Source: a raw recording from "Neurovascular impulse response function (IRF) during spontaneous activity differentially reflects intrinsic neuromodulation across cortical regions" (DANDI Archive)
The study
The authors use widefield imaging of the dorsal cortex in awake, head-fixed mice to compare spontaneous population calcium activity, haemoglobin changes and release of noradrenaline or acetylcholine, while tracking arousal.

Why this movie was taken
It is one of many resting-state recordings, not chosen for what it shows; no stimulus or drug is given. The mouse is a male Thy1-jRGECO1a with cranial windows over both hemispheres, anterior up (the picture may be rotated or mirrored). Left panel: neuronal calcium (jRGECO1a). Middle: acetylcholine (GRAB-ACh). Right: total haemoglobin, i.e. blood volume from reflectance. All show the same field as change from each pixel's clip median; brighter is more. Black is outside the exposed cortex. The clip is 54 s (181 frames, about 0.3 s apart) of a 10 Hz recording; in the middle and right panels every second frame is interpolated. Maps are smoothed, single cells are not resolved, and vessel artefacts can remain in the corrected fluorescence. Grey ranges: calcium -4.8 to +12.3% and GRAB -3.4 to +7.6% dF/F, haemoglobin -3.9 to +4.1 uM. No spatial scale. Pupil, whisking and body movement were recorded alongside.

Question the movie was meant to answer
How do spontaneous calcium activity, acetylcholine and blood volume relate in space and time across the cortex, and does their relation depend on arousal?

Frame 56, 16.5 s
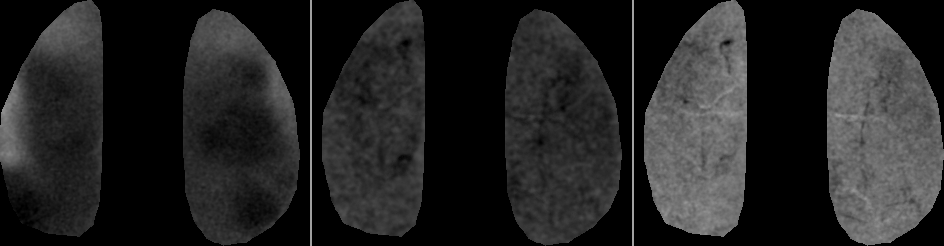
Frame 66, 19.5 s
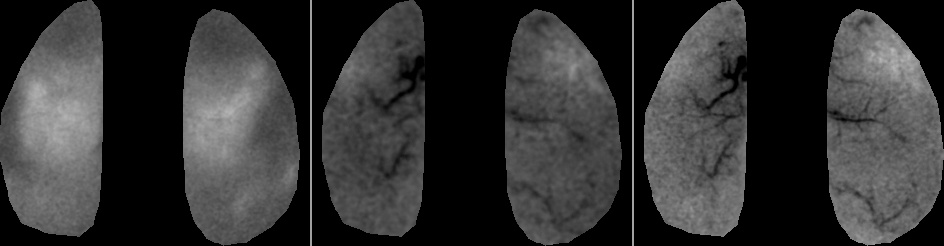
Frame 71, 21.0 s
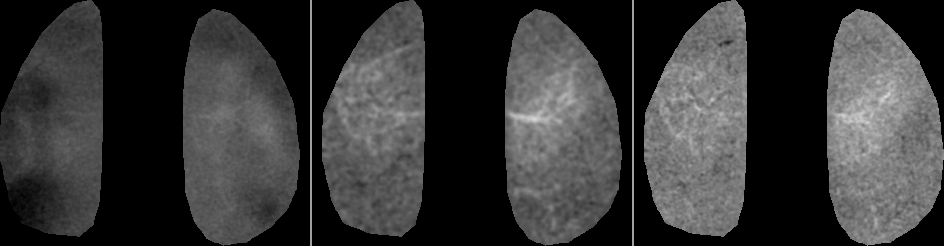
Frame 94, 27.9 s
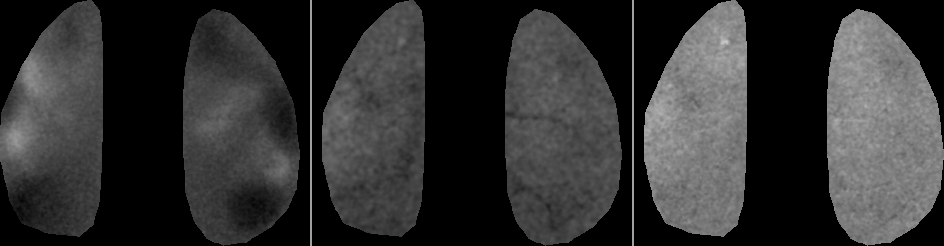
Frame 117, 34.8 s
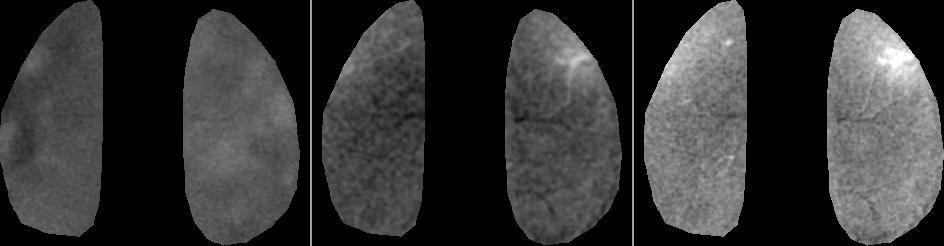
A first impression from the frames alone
Similar local firing draws a much larger blood response at 34 s than at 18 s. Seen: the anterolateral calcium focus at 18.3 s resembles the one at 33.9 s in place and brightness. The first is followed by a modest haemoglobin rise (19.5-19.8 s), the second by a near-saturated patch with bright branches (34.8-35.4 s). The first response coincides with a bilateral burst, raised whisking and emptying of large vessels; the second follows a quieter, smaller-pupil period. Inference: arousal-linked constriction or vascular history may set neurovascular gain. Longer activity before 34.2 s could also explain part of it.

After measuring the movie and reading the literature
Similar cortical activity, unequal blood response, cause unsettled
In one resting mouse, a small patch of cortex was active twice in much the same way, yet local blood volume rose about 1.5 times more per unit of activity the second time, a difference that is ordinary within this recording and cannot be pinned on the animal's arousal.

What cannot be tested comes first. Noradrenaline was not measured in this mouse, the comparison is one event pair, and only 54 s are available. The tests of arousal that could be run mostly came out against it.

A patch of anterolateral cortex, mirrored across the midline, was active at 17.7-18.9 s and again at 32.4-34.2 s, with the right peak in the same place and slightly brighter the first time (8.0 vs 7.1%). Blood volume over it then peaked at +1.66 uM and at least +3.48 uM, with a quarter of pixels clipped in the second event. The reader saw this correctly on the right. On the left the rises are equal, 1.95 vs 2.01 uM.

During the first event blood volume fell across both hemispheres, which lowers its visible peak. The starting level was also lower, but how much this matters depends on the baseline: the right rises are 3.0 vs 3.6 uM with 2.1 s of baseline and 2.1 vs 4.0 with 9 s.

Relative to each hemisphere, the rise per unit calcium is about 1.5-1.6 times higher in the second event at the right calcium site, the right blood patch and the left site. It exceeds 1 in 288 of 288 choices of region, kernel and baseline. Those are repeats of one comparison, not replicates. Without subtraction, the slowest kernel removes the right-hand difference. At the blood patch, local integrated calcium is itself 1.2-1.3 times larger in the second event, explaining part of that contrast.

Fixed responses fitted without the second event predict 1.4 uM where 3.6 was seen. Fitted without the first, they overpredict the first (4.7 vs 3.1) and miss the second by little. Which event is unusual is therefore undecided. Nor is the spread rare: 9 of the 18 other pairs of foci in the clip differ about as much.

Preceding pupil was larger before the first event (62 vs 54%), and within the clip gain tends to fall with it (rho -0.68, p 0.064, four bilateral pairs). At the same site, seven events from two clips of this mouse show no relation (rho +0.11). One of five other movies agrees nominally, one opposes it nominally, and the rest show nothing or too little. The acetylcholine panel follows haemoglobin at zero lag and cannot arbitrate.

The dataset abstract already reports state-dependent coupling explained by noradrenaline, and a global, pupil-linked vascular component on top of local responses is known (PMC4922613). What is left is one well-matched example whose mechanism is open: changed gain, added vasomotion or activity the indicator does not report.

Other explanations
1. Integrated calcium under one fixed response. For: local calcium integral is 1.2-1.3x larger in event 2 at the blood patch; slowest kernel (3 s) gives unsubtracted right gain ratios of 0.95 and 1.07; a 2 s kernel predicts a raw drive ratio of 1.16 against a raw rise ratio of 1.22. Against: local ratios stay at or above 1.24 in all 288 choices, and held-out fits underpredict event 2. As full account 0.2.
2. Global offset and low start. For: largest effect on the peak level; left raw rises equal. Against: the local ratio survives hemisphere subtraction, and a 9 s baseline removes the start difference. As full account 0.15; as contributor to the visible contrast 0.8.
3. Arousal-linked gain. For: preceding pupil about 62 vs 54%; in-clip rho -0.68 p 0.064 from 8 foci in four bilateral pairs, -0.71 p 0.031 with n 9 including two near-zero-drive foci, but -0.43 p 0.34 with another kernel. Against: same site in two clips of this mouse, rho +0.11 p 0.82, n 7; main clip alone -0.10, n 5; rec_16137725 has gains of 0.60-0.73 at pupil 62-63; adding pupil does not rescue the fit; pupil at the events is close, 59 vs 57. 0.2.
4. Ordinary variability or vasomotion added to event 2. For: 9 of 18 other pairs differ about as much. Against: held-out errors of 2.7-5.5 sd, though from imperfect models. 0.35.
5. Activity not reported by Thy1-jRGECO1a, or imperfect haemoglobin correction. GRAB follows haemoglobin at zero lag (r 0.89). Not testable. 0.25 as contributor.

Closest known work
Nearest opened paper: PMC4922613 (passages), awake mouse visual cortex haemodynamics as a local plus a global part, the global part tracking pupil. Same: local response on a global fluctuation. Differs: stimulus-driven, no calcium. Left as new: one matched calcium pair in which the local part itself is unequal per unit calcium; no new principle.
Source abstract (record; paper not available): same data and question, whole-recording regression with NE instead of matched foci.
PMC10592480 (passages): red calcium plus HbT in awake mice, larger anterolateral frontal fluctuations at low arousal, coupling consistent with a gamma response; no matched-focus gain in the passages read.
PMC7758068 (passages): coupling strongest in NREM sleep and, citing Winder 2017, similar across awake arousal states, which speaks against rival 3.
PMC11209646 (passages): pupil relates differently to voltage and haemodynamics by region.
PMC11177117 (passages): similar imaging system with crosstalk and haemoglobin correction; technical.

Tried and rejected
Corrections to my first report: it said integrated calcium is lower in event 2 without limit; that is true at the calcium site, reversed for the local part at the blood patch. It gave the local integrals as 15.7 vs 11.7; the correct values are 15.8 vs 12.5. It said about half of the contrast was baseline; this runs from none to two thirds with the baseline window.
Processing: subtracting each pixel's clip median shifts levels, not rises. Choice of clip sets what counts as a pair. Clipping lowers event 2, so it cannot create the difference; 25th-percentile traces keep rise ratios of 1.20 and 1.47 right and 0.97 left. Subsampling to 0.6 s without filtering could misplace or add cardiac noise to a peak; quiet real-frame sd is 0.5-0.6 uM. Hemisphere subtraction can create local contrast, so unsubtracted ratios are given too. Fluorescence correction error could alter the calcium denominator.
Rejected: focus displacement; GRAB as independent predictor (r 0.89 right, 0.76 left). Not used: single-gamma left fit (negative gain); gain CV in a check distorted by a near-zero-drive event; correlations from 3 foci in rec_16137725.

